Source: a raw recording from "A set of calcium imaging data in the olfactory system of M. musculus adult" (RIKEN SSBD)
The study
In vivo two-photon GCaMP imaging at several stages of the adult mouse olfactory system, comparing activity during nasal airflow and during odors at several dilutions.

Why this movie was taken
It is one trial of a concentration series (other trials include octylamine 1:900, 1:300, 1:100 and a blank); it was not chosen for what it shows and may be uneventful. A living, tracheotomized mouse receives artificial sniffing, one cycle per 0.6 s (inferred). GCaMP3 (brighter when calcium rises) is in mitral/tufted cells, probably their dendrites in glomeruli (inferred). Odor: octylamine 1:8100, from the file label. Stimulus times are not recorded; onset near 55 s is inferred from other sampled trials of the series. Both panels show the same 509 x 24 µm strip, 0.66 µm per pixel. Top: fluorescence, lightly smoothed. Bottom: dF/F against the 48-53 s mean, 4 µm blur: black no change, red +30%, yellow +80%, white +150% or more, blue -25%, cyan -50%. 207 frames, 0.106 s apart, each the mean of 3 scans, cover 48.0-69.8 s of a 73 s recording. No motion or bleaching correction; detector offset not subtracted.

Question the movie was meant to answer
Does fluorescence in this strip change during the trial at this dilution, and if so where, when and in which direction?

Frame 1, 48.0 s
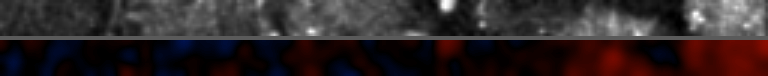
The strip probably crosses several glomeruli of the olfactory bulb, where sensory axons that share one odorant receptor type excite the apical dendrite tufts of mitral and tufted cells. GCaMP3 in those cells brightens as calcium enters during synaptic drive and firing. The patches of textured fluorescence fit dendritic neuropil, and the dark gaps between them are probably unlabelled periglomerular cell bodies or blood vessels. The compact, very bright body in one gap could be a labelled tufted-cell soma or a thick dendrite seen end-on.

Each artificial sniff draws air over the olfactory epithelium. In other work, airflow alone can drive some glomeruli in time with sniffing, partly because sensory neurons also respond to mechanical force [PMC7378796], while local inhibitory interneurons shape or suppress mitral/tufted output. The experiment asks whether very dilute octylamine, an amine, adds to or reduces this ongoing activity.

Odor is not expected for about another 7 s, yet the system is not uniformly quiet. Two neighbouring bright patches at one end of the strip sit about 10% above their own 48-53 s mean, and the compact body almost as much, while the rest stays near baseline. These patches may be caught near the peak of a sniff-driven or spontaneous calcium rise; a single frame cannot separate that from slow drift or tissue movement.

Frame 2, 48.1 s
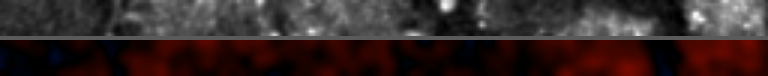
Mild elevation now extends beyond the two end patches into the broad neuropil patches through the middle of the strip, while the far opposite end stays near baseline. The gain is small, about 4-6% above the 48-53 s mean in the middle. The two patches noted earlier remain about 10% up, so their elevation has lasted at least two frames.

If this is calcium, mitral/tufted tufts in several putative glomeruli may be receiving excitation together, as a shared airflow input or common bulbar network drive would produce. Odor is not expected yet. One 0.1 s step is only about a sixth of a sniff cycle, so rhythm cannot be judged, and a slight focus shift could also brighten many patches at once. The compact bright body has already fallen from about 8% to 3% above its mean, so it may be leaving a brief calcium rise of its own just as the middle patches enter theirs; two frames cannot separate that from movement at its edge.

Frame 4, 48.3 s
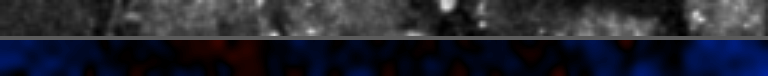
The brief elevation has ended and, in the two end patches, reversed: putative mitral/tufted tufts that were about 10% above their 48-53 s mean at 48.1 s are near it at 48.2 s and about 5-10% below it at 48.3 s. The opposite end, which had not risen, also dips by about 5%. Part of the neuropil between them stays slightly raised, so the regions do not fall in step.

This speed argues against the slow drift I considered earlier. The falling phase of a sniff-locked calcium signal could explain it, with glomeruli differing in phase as their sensory input or local inhibition differs. "Below the mean" need not signify active suppression, because the reference averages peaks and troughs. GCaMP3 is quick enough: in cortical dendrites its signal halves in about 0.2 s after a short spike burst [PMC3465963]. A breathing- or pulse-related focus shift remains an alternative. A return near 48.6-48.7 s would support a 0.6 s rhythm, but would not by itself separate calcium from movement.

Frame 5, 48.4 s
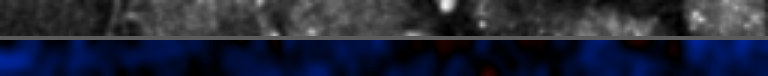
The dip has become nearly strip-wide: the middle neuropil that was still slightly raised at 48.3 s has now fallen to about 5% below its 48-53 s mean, joining the patches at both ends, which are about 7-8% low. It therefore lagged the others by about one frame rather than behaving independently.

A shared trough fits putative mitral/tufted tufts losing excitation between sniffs, with the glomeruli slightly out of phase. Release of airflow drive could produce it without any added inhibition. The dark gap around the compact bright body stays near baseline, as expected if the change belongs to labelled dendrites, but this is weak evidence because the unsubtracted detector offset shrinks fractional changes in dim areas.

The texture within the middle patch keeps nearly the same layout, so large sideways movement is unlikely, though a small focus shift remains possible. With odor not yet expected, this belongs to baseline variability.

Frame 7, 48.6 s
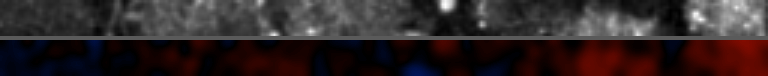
The putative mitral/tufted tufts have begun a new calcium rise, about 0.6 s after the elevation seen at 48.0 s, so the return I predicted has occurred. The two end patches lead: they swing from about 7% below their 48-53 s mean at 48.4 s to slightly above it at 48.5 s and about 10-13% above it by 48.6 s. The middle neuropil follows about one frame later and gains less, while the opposite end only recovers toward baseline.

The earlier rise had the same order, end patches first and middle next. That fits glomeruli whose receptor neurons respond to airflow with different strengths and delays, so each artificial sniff probably renews excitation without odor. Because the mouse breathes through its trachea, its own breathing need not follow the nasal sniff, but it could have a similar period and shift the focus. One repeat cannot exclude that.

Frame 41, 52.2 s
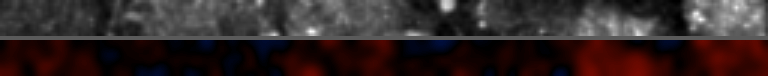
The putative mitral/tufted tufts still fluctuate with a period of 0.60 s and show no clear lasting change in fluorescence since 48.6 s. In the latest cycle the two neighbouring end patches fall to roughly 10% below their 48-53 s mean by 51.9-52.0 s, then rise about as far above it by 52.2 s. The middle neuropil again recovers later.

The opposite end also has a cycle, peaking at about 8% near 51.8 s as the end patches fall. Across the cycles so far it lags them by about 0.13 s, the middle patches by 0.08-0.12 s, and the delay steps at a dark gap between patches rather than growing smoothly along the strip. That fits separate glomeruli receiving airflow-driven excitation at different delays, or inhibition shaping their timing, better than tissue tilting. The tissue's slight sideways movement also has a faster rhythm, near 0.37 s, probably the animal's own breathing or pulse, so it is not what paces these swings. A small focus shift in time with the sniff remains possible.

With odor not expected until about 55 s, a response would have to shift the average level, swing size or timing across several cycles.

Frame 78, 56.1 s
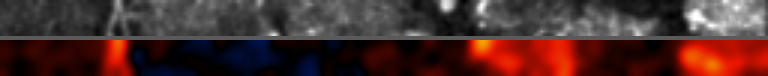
Putative mitral/tufted dendrites have entered a selective calcium rise, probably a response to octylamine given the inferred onset near 55 s. The outermost end patch and the neuropil beside the compact bright body's gap were still at baseline at 55.0 s and rose together within a frame, at 55.1 s. In the last sniff cycle the outermost patch stays about 25-50% up and the gap neuropil about 25-40%, with its brightest dendrite near 60%. A thin forked process toward the opposite end climbs more slowly, to about 40% by 55.9 s. It is probably a dendrite of an activated cell, since the neuropil beside it does not share its rise.

Persistence through more than a cycle, with neighbours near baseline, favours receptor-specific excitation over a focus shift. A blank trial shows no such rise in these three places.

The inner end patch still cycles, from near baseline to about 30% above it at 55.8 s and back, so it now behaves separately from the outer patch I had paired it with. On the middle side of the thin process, the neuropil misses its expected sniff peak near 55.3 s, lies about 10% below baseline at 55.6 s and recovers by 55.9 s. Inhibition may cause this, but the same patch also skips a peak at this stage of the blank, so odor need not.

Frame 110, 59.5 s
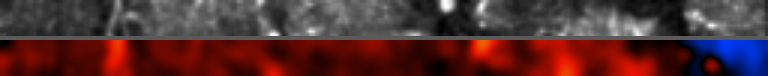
The putative mitral/tufted tufts in the outermost end patch have switched from excitation to suppression. Their neuropil was about 25-35% above baseline at 56.1 s, fell through baseline at about 57.2 s and now stays roughly 10-25% below it through the last full cycle, locally near 30%, deepest near 59.1 s, so this is not just a sniff trough. Its sniff swing has also shrunk, to roughly a third of its pre-odor size. The response was therefore transient in this patch, although the thin forked process and the neuropil beside the compact body's gap remain clearly elevated.

Suppression below baseline suggests that these tufts have lost some of their ongoing airflow-driven calcium. Inhibition recruited by the odor, from periglomerular or granule cells, or receptor-neuron fatigue after strong drive could cause this. A rebound after odor ends is less likely, because the neighbouring excitation continues. Fine processes within the patch hold position and remain at or slightly above baseline, which argues against wholesale drift, though a small focus change is possible. The same patch drops only a few percent in a blank trial.

The inner end patch still cycles, from near baseline to about 30% above, and the middle neuropil now averages about 5-10% above baseline.

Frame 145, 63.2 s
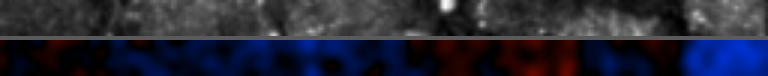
Most of the octylamine-associated excitation has ended, and its end was marked by a burst elsewhere. At 61.1-61.5 s the middle neuropil next to the thin process, which had averaged only about 5% above baseline, surged to about 35%, and the opposite end to about 16%. Over the same half second the middle patch nearer the gap dropped from its mild elevation to below baseline and the thin process lost what remained of its rise. So abrupt a switch, about 6 s after onset, probably marks odor removal. The burst could be release from odor-recruited inhibition; in other work some cells around glomeruli fire at odor offset [PMC3578271]. It is gone by about 62 s.

The outermost tufts are partly released from suppression. From 61.6 s they regain a wide cycle, most recently from about 20% below baseline at 62.7 s to near it at 62.9-63.0 s, then falling again. Their average remains about 9% low, so recovery is incomplete. The inner end patch now cycles only slightly around baseline.

The compact bright body climbed slowly to about 20% by 61-62 s and is now declining; it also rises in a blank trial, so octylamine need not be the cause. The middle neuropil settles about 5% low, while tufts beside the body's gap remain mildly raised. Lingering inhibition or reduced airflow drive could cause the dip, though focus drift may contribute.

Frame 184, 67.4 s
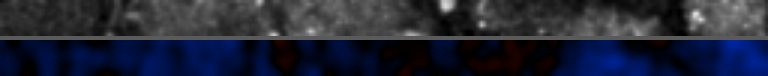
The outermost putative mitral/tufted tufts have come out of suppression. Their peaks first rose above the pre-odor mean again at about 63.6-64.2 s, and they now swing from about 15% below it at 66.8-66.9 s to slightly above it at 67.2 s, then fall again. The swing is about as large as before odor, though the average remains about 5% low. Such recovery fits fading odor-recruited inhibition or receptor neurons regaining their airflow response, and shows that the loss was reversible.

The middle and opposite-end neuropil, however, stays roughly 3-8% low on average, lowest near 67.0-67.2 s as the end patches peak, so the regional timing difference persists. The inner end patch still cycles, but now mostly below baseline. This slight dimming appeared as a step after the stimulus and then held steady in the middle patches, whereas bleaching should accumulate, and the patch beside the thin process dims as much in a blank trial. It is therefore not specific to octylamine; weaker airflow drive, a general after-effect or slow focus drift remain possible. Tufts beside the compact body's gap have fallen from mild elevation to near baseline, so little clear octylamine excitation remains.

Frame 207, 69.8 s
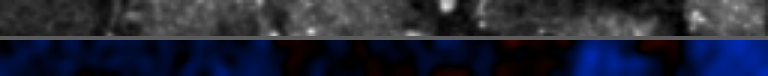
The putative mitral/tufted tufts have essentially returned to their airflow-driven rhythm, with no clear octylamine excitation left. The outermost tufts fall to about 15% below their pre-odor mean at 69.3 s, reach it at 69.5-69.6 s, and are about 14% low again by 69.8 s, much like the cycle at 67 s. The trough here is therefore a sniff phase, not renewed suppression. The inner end patch shares the timing but stays below its mean through this last cycle, so its recovery is less complete.

Neuropil near the compact body's gap hovers around baseline and rises slightly at 69.6-69.7 s, and the middle patch next to it is also near baseline. The patch beside the thin process stays low, about 10% at 69.5 s. So uneven a dimming does not fit bleaching as the main cause; local inhibition, reduced drive or uneven focus drift remain possible.

Overall, the trial shows selective excitation, suppression of the outermost tufts, a brief burst as the odor response ends, then recovery. A blank trial lacks the excitation and the deep suppression, which ties both to octylamine; the stimulus times are still only inferred.

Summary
Mitral/tufted dendrites in glomeruli carry the output of receptor neurons sharing one receptor type, and local interneurons adjust that output. In this strip, the putative tufts already fluctuated with a period of 0.60 s before odor, by about 10% either way in the two end patches and less elsewhere, with other patches lagging by up to 0.13 s. This probably reflects airflow drive: the order repeats in the other trials examined, and the tissue's slight sideways movement has a different rhythm, near 0.37 s.

At 55.1 s the neuropil beside the compact body's gap and the outermost tufts brightened within one frame. The gap neuropil peaked at about 40% on average near 56.4 s, with sniff-like pulses, declined steadily and was mostly over by 62 s, leaving small pulses until about 65 s. The thin forked process rose more slowly, to about 40%, and faded by 61.7 s.

The outermost tufts peaked at about 35-50%, fell through baseline at about 57.2 s, lay 10-25% below it until 61.5 s with little sniff swing, and largely recovered by about 64 s. At 61.1-61.5 s, as odor probably ended, the middle neuropil beside the thin process burst to about 35%.

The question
Fluorescence does change, selectively and in both directions. It rises from 55.1 s in the gap neuropil, the thin process and the outermost tufts. The outermost tufts then fall below baseline (57.2-61.5 s). The inner end patch pulses more strongly, averaging about 15% up, and one middle patch bursts at 61.3 s.

The blank trial lacks the rises in the gap neuropil and thin process and the outermost tufts' excitation and deep suppression, so these are probably caused by octylamine at 1:8100. The blank is not silent: the patch beside the thin process rises up to 37% from 56.1 s and the compact body also brightens, so changes there cannot be credited to octylamine. A late dimming of 5-10% also occurs in the blank. Stimulus times remain inferred, and each dilution was seen once.

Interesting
1. The gap neuropil's sniff pulses grow from about 2% before odor to 7% during it, and peak about 0.1 s earlier in the cycle. Odor arriving in pulses may give a weakly airflow-sensitive glomerulus a strong, earlier sniff rhythm. I am fairly sure of the pattern, less of the cause. Changing the sniff rate, with a motion reference dye, would test it.

2. Weaker odor excites some tufts more. The outermost tufts' first rise is largest here (about 36%, against 9-15% at 1:900 to 1:100), and the inner patch goes from +16% here to -16% at 1:100. Excitation that falls as concentration rises is common in mitral/tufted glomeruli and has been modelled by inhibition between glomeruli [PMC11908152]. The later suppression may instead reflect lost excitatory input, since suppressed mitral/tufted calcium usually comes with reduced glutamate [PMC8059884]. Trial order could also matter. Imaging glutamate or receptor axons in these glomeruli, or blocking GABA receptors locally, could separate these.

3. The patch beside the thin process averages about 15% up in the blank but only about 3% here, then bursts when odor probably ends; smaller bursts occur at 1:900 and 1:300 and none clearly at 1:100. Octylamine may hold back a glomerulus driven by something in the blank airstream. This is a guess; varying odor duration would test it.

4. A response at so low a concentration could involve TAARs, whose glomeruli are the most amine-sensitive in the dorsal bulb [PMC6056506]. Whether octylamine uses them here is a guess. Mapping labelled TAAR glomeruli or deleting the receptor genes would test it, and tracing the thin process in a z-stack would show whether it belongs to a responding glomerulus.

